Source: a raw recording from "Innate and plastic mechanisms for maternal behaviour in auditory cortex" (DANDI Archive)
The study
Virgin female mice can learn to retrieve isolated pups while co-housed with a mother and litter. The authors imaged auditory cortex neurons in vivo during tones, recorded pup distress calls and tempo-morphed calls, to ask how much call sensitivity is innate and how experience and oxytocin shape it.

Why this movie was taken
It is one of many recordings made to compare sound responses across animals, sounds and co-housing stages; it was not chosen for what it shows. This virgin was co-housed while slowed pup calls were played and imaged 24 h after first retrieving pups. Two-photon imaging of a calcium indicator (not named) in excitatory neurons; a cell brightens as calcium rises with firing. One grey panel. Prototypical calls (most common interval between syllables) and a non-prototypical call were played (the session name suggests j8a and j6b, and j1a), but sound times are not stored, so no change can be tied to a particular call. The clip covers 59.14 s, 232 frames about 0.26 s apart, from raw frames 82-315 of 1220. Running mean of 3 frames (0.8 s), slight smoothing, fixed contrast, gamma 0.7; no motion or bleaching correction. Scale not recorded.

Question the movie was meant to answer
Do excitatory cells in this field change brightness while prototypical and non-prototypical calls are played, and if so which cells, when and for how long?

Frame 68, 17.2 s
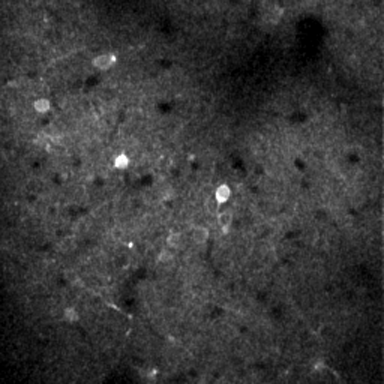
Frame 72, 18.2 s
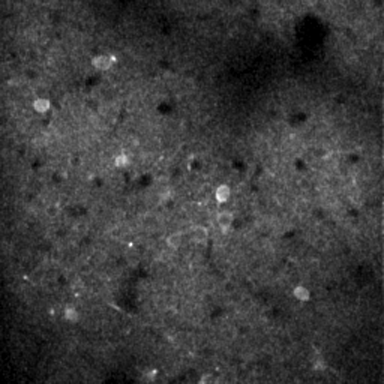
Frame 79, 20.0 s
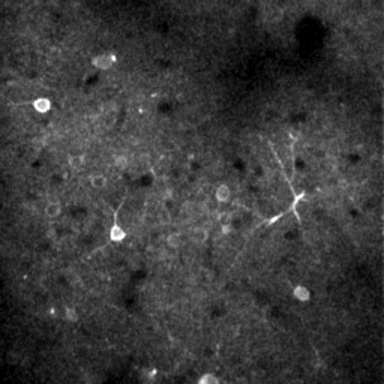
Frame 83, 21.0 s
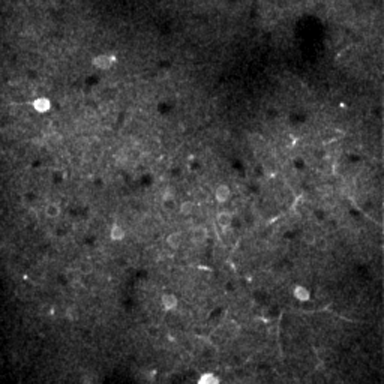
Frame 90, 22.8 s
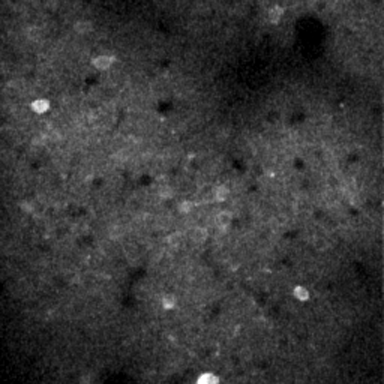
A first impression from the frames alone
A recurring group fires as a unit and is usually followed about a second later by a second group. Frames show the lower-left soma, compact spot, streak or dendrites and lower-right process lit together near 17, 26.6, 30.2 and 48.1 s. After the first three, the lower-right and lower-edge somata rise (18.2-18.4, about 28.2 and 31.0 s). After the fourth, a different lower-edge soma with an ascending process lights at 48.9 s and the lower-right soma does not. Inference: this could be an ordered ensemble sequence, either two populations with different latencies to a call or recurrent propagation. The changed second step in the fourth event could reflect a different sound. The second group also rises without the first (36.5 and 39.7 s), so the order is not obligatory.

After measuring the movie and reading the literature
A co-firing cell group, with a loose follow-up
In the hearing cortex of one mouse being played pup calls, five cell bodies and fibres spread over the field lit up together four times in a minute, and after three of those four a second pair of cells lit up about a second later, but that order was not found in two other recordings of the same field.

What could not be tested comes first: sound times and behaviour are not stored, most raw frames are not in the clip, and my defocus test failed. Cause and mechanism are therefore untested, and the claim covers one field in one mouse.

The first half of the observation holds. A lower-left soma, a compact spot, a streak, a distant lower-right process and a lower-edge spot rise together in four of four events, at about 16.8, 26.2, 29.7 and 47.7 s. Their rises correlate at 0.66; random region sets reach 0.11. Ten more regions picked on the first two events all followed the group in the last two. The 0.8 s running mean does not explain this: every third frame alone gives 0.64-0.73. Resting ring-shaped cells change little, though a dark vessel patch brightens too. The group is not strict: the streak is weak once and the edge spot fires alone. Some parts may belong to one cell, leaving perhaps three or four neurons. In two of two further recordings of the field, the set is again more synchronous than random sets, but more weakly.

The second half is weaker. Lower-right and lower-edge somata rise 0.7-1.6 s later in three of four events. The order beats chance here (p=0.004-0.034), but the regions were chosen because they showed it, and a 59 s excerpt gives only three instances. Ordered pairs are not in excess across the field, and neither further recording shows the order (p=0.72, 0.19), though the second pair was near silent in one. In the other, its only joint rise began before the first group. The second pair also fires alone, and the supposed substitute cell starts almost with the first group.

Are these call responses? Population rises in five recordings share a 10.24 s phase (p=0.001), but a search over all periods gave p=0.09. On this provisional clock one of four events falls at the common phase and locking is not significant, which weighs against a simple call-onset response without excluding it. Nor are the events clearly field-wide bursts.

The best reading is a recurring co-active ensemble with a loosely related second pair. Ensembles in and between sounds are known in mouse auditory cortex (PMC6737089); what is left as new is this instance. The source paper could not be opened; its record does not mention it. All 1220 frames and the call log would decide whether the order is real.

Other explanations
1. Call-evoked early and late (onset and offset) populations, about 15%. For: separate onset and offset cells are known; a lag near one second could match a call's length (inference). Against: on the inferred clock 1 of 4 A events is at the common phase; the lag varies; B occurs without A. Needs the call log, not available.
2. Intrinsic ordered sequence or propagation from A to B, about 10%. For: 3 of 4, narrow lag peak. Against: three instances, post hoc regions, no overall excess of ordered pairs, 0 of 2 recordings.
3. A is one neuron seen in pieces. Possible for spot, the segment at (125,267), streak and nearby beads, which would also inflate the held-out count since several of the 10 lie close by. Unlikely for all of A: lower-left soma and process are about 250 px apart, and amplitudes and solo events differ. Independent cells in A may be only 3-4.
4. Axial motion or global artefact, about 3%. Against: four resting ring-shaped regions change -2 to +11% while spot and process change +67 to +311%. Mixed: a resting top soma changes +18% in event 1, beside a dot that lit, and a dark vessel patch rises 15-72% on a very low baseline, consistent with out-of-focus light. Trace correlation with static-structure similarity is -0.2 to -0.5 for A.
5. Movement or arousal: cannot be tested; compatible with the best explanation.

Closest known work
Nearest: PMC6737089 (opened, passages): two-photon imaging of mouse A1 pyramidal cells shows ensembles active within or during successive time windows, spontaneous and sound-evoked, of widely varying size. Same: co-active groups in and between sounds. Left as new: only that named elements of one field recur together within a minute and partly across recordings in a co-housed virgin, and a possible, unreplicated one-second follow-up.
PMC8186908 (opened, passages): all-or-none auditory cortex population responses; cites evoked activity recapitulating spontaneous patterns. Differs: transcranial imaging under anaesthesia and slices.
PMC4168681 (opened, passages): spiking in network events or 'packets'. Differs: slice, laminar order.
PMC8057817 (opened, passages): onset and offset cells in awake mouse auditory cortex. Differs: timed sounds, many trials.
PMC10372447 (opened; only abstract returned): clustered layer 5 network activity. Differs: deep layer, projection type.
PMC8387235 (opened, passages): virgin co-housing, unit and photometry call responses; no ensemble order.

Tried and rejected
- Axial-motion estimate from static-structure similarity: positive control failed (extra blur raised similarity to 0.83; a 1 px shift gave 0.77), so not used.
- Linking A or B to the recovered 40- or 20-frame clock: no significant locking.
- Counting ordered pairs across all automatic regions: not above chance.
- Reading A as part of field-wide bursts: weak.
- Reading the event-4 soma as a late replacement step: rejected, it starts nearly with A.
- Automatic joint-event counts for B in 15981193: discarded, its traces are near noise and each is scaled to its own maximum. In 15981191 B's one joint event (0.5 s) begins before A's (1.0 s).
- Processing artefact: the 3-frame running mean blurs timing by 0.8 s, but shuffles carry the same blur, and using only every third frame leaves A synchrony at 0.64-0.73. Projection is not involved. The excerpt, 232 of 1220 frames, limits the order to four events and could make it look regular.
- Literature: searches for sequences, packets, ensembles and onset/offset cells gave no report of this exact pattern; only open papers are searched.

